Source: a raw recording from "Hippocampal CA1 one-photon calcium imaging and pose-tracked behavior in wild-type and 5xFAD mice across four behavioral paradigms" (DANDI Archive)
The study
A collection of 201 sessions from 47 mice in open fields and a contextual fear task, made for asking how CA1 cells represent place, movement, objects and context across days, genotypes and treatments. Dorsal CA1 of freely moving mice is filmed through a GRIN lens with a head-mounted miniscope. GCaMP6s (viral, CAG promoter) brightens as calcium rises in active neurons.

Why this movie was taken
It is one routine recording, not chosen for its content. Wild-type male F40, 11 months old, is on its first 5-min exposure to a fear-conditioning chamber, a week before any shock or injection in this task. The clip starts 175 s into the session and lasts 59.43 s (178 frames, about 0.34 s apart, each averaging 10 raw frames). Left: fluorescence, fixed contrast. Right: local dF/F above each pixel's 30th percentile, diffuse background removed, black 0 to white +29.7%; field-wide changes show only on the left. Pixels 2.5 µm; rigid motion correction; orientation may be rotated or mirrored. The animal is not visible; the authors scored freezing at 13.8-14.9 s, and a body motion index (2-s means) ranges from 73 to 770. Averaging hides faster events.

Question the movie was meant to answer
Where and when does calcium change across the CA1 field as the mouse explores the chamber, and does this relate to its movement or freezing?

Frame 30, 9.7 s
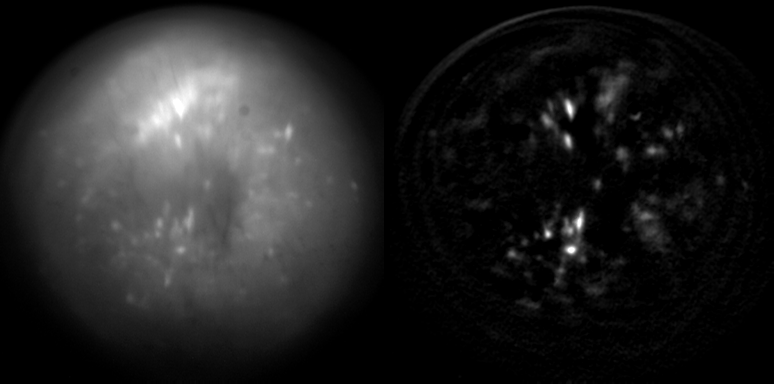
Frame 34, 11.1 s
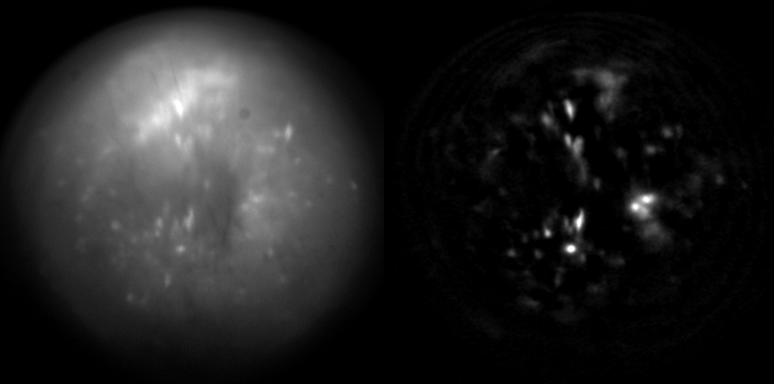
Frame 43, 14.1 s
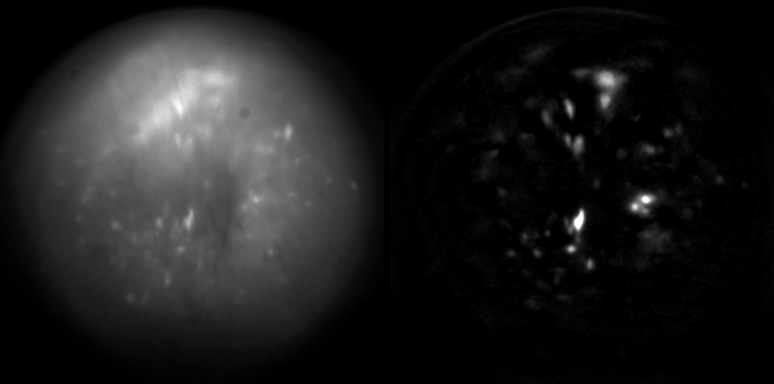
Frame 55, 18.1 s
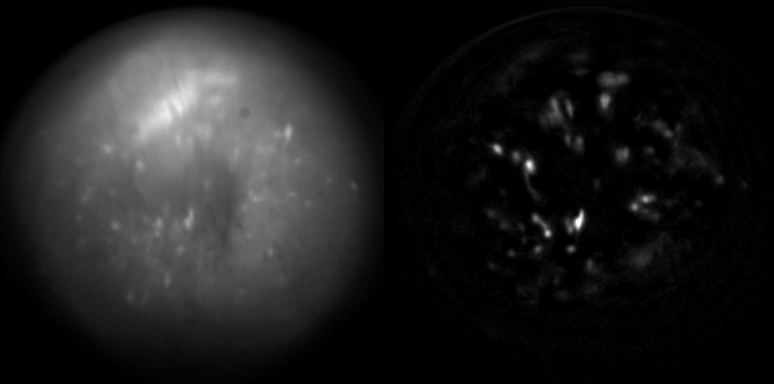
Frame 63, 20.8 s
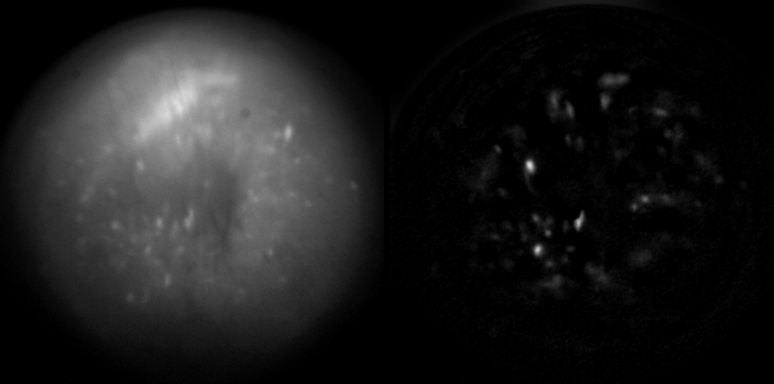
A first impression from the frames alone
Blurred local glow repeatedly precedes focused somata that light up inside it or at its edge. Seen: several soft patches appear before sharp somata at or beside the same site. A flank haze at 9.7-10.1 s precedes the adjacent flank pair at 11.1 s. An upper haze at 9.7-11.8 s precedes a compact soma within it by 13.4 s. A hazy disc at 23.5 s sharpens into the soft-edged soma by 24.5-25.2 s. The striped haze at 31.2-32.2 s precedes somata there at 35.6-38.9 s. A flank haze at 47.3 s lies beside the soma that is at the display ceiling by 50.4 s. Inference: local neuropil or dendritic input, or deeper cells, may become active before the focused soma fires. The notes treat these hazes only as out-of-focus contamination. Cautions: lags vary from about 1 to 7 s, some hazes (lower field near 21 s, flank near 41 s) have no clear soma following, and I picked these cases by eye.

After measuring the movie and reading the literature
Soft glows only weakly forecast nearby neurons
Blurred patches in this mouse hippocampus movie do brighten on their own, but a sharp neuron clearly follows close by in only two of the five cited cases, and across six movies 29 of 127 patches were followed nearby against about 21-22 expected by chance, a small excess that is not secure without the movie that suggested it.

The decisive test, source extraction on full raw sessions, cannot be run on these clips; what follows is a partial answer.

CA1 is packed with neurons and a miniscope merges light from many depths, so a blurred patch may be a cell or dendrite out of focus, or many fine processes. The first reader saw such patches before sharp somata and asked whether local input or deeper cells become active first.

The patches are real rises in light, not displacement or a focus step. The order holds in two of five cited places. On the flank a haze rises 1.3 s before a sharp pair about 40 um away, and both remain as separate patches. In the upper field a glow precedes a compact source whose own pixels had brightened with it. Both glows start together at frames 29-30, so they are not independent.

The other three fail or are weak. The hazy disc and sharp soma are one cell, weak then strong, which had already fired. The soma credited to the striped haze is 68 um away and had stepped up twice before. The last haze is 77 um from its soma, which began a frame earlier and belongs to the same flank pair as the first case. One pair credited to two glows argues against a fixed link.

The counts are mixed. In the main movie, all detected hazes show no excess. Prominent hazes do: merged into independent clusters over six movies, 29 of 127 are followed within 50 um, against 22.2 expected when haze positions are swapped (p=0.026) and 20.6 when times are shifted (p=0.002). Synthetic hazes show that the detector does not create this. Without the movie that suggested the idea it is 20 of 103 against about 15.5 (p 0.056-0.085), F34 leans the other way, and no other single movie is significant. Rings around sharp events show no secure rise before onset, with or without background removal; F34's apparent rise goes when the soma itself was quiet. Motion correlates with haze onsets in opposite directions in different mice.

I therefore read most sequences as coincidence among distinct blurred sources, plus weak-then-strong firing of one cell, and leave a small true lead open. Depth, compartment and cause were not observed. Coarse, blurred one-photon background is established (PMC5871355). A field-wide diffuse signal leading somata by about 2 s is published for striatal cholinergic neurons (PMC6338468); only a local CA1 version would be new, and it is not shown here.

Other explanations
(a) Same neuron, weak then strong transient, the weak one looking hazy. About 0.9 for the disc, plausible for the upper patch. For the pooled lean it explains a part only: lead/lag 16/7 within 18 um but also 28/18 at 18-50 um.
(b) Local neuropil or dendritic input, or deeper cells, linked to the later soma. About 0.2. For: the pooled excess, and single lagged haze-soma correlations outside the episodes of 0.32 (flank, 1 frame), 0.29 (upper, 15 frames) and 0.26 (striped, 20 frames), untested for significance and among 28. F34's ring rise (25-50 um, z=2.0) also favours it, but vanishes for quiet-core events (z=-0.9). Against: opposite lean in F34 clusters; no secure ring rise; excess not secure without main. The mechanism itself is untested: depth and compartment cannot be seen here.
(c) Focal shift turning blur into a soma. About 0.03; no shift or sharpness step at named onsets.
(d) Shared trigger with movement. Flank haze, upper haze and lower cluster start at frames 29-30, in the bin of highest motion (770). But haze onsets against motion give mixed correlations: main 0.17 (p=0.37), F34 0.14, F41 -0.43, F14 0.42, F19 0.22. About 0.15 as a general cause; one shared onset still makes cases 1 and 2 dependent.

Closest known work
Nearest: PMC6338468 (opened in passages). GRIN-lens one-photon GCaMP6s in freely moving mice; striatal cholinergic neuropil rises about 2 s before somatic events. Same: optics, indicator, diffuse-before-soma order, lag. Differs: striatal interneurons, neuropil synchronous over the whole field, attributed mainly to integrated back-propagating spikes. Left as new: only a possible local version in CA1, not established here.
PMC5871355 (CNMF-E, opened in passages): coarse background put down to out-of-focus fluorescence or neuropil; no haze-before-soma lag in the passages read.
PMC12933062 (opened in passages): two-photon CA1 in freely moving mice, no local clustering of place cells; a prior against local grouping, but tests tuning, not lag.
PMC8196201 (not opened, abstract seen): glutamate input to CA1 place cells; different method and scale.

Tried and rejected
A check traces used misread coordinates; repeated in a check. The multi-scale detector put hazes at fine scales and was replaced by a peak-width ratio, which recovers the named hazes and somata but classes the disc as focused, and the brightest pair overlaps the haze range. The loose detector is noisy (237 negative-going against 475 candidates), so prominent events were tested (36, against 10 negative-going, in main). At a stricter cut, pooled 12 of 44 lead against 9.2 expected (p=0.096). At 80 um, pooled 60 of 164 lead against 56.6 (p=0.27). Positive control: added followers were found in all runs. Processing: rolling background removal could hide broad neuropil, so rings were repeated with only the whole-field mean removed; no secure lead. Ring cores rose early in main (z=2.1) and F34 (2.9) and fell in F14 (-2.4 to -2.9), so earlier firing at the site contaminates that test. Averaging 10 raw frames cannot create lags of 1.3 s or more, but could make a half-frame onset look faint (disc, frame 67). One-photon projection merges depths, so it can produce the apparent 'inside or beside' placement. A 59-s clip gives few independent shifts, and several thresholds were tried; p values are uncorrected. Not run: full sessions, 10x faster frames, CNMF-E; only the clips are available.

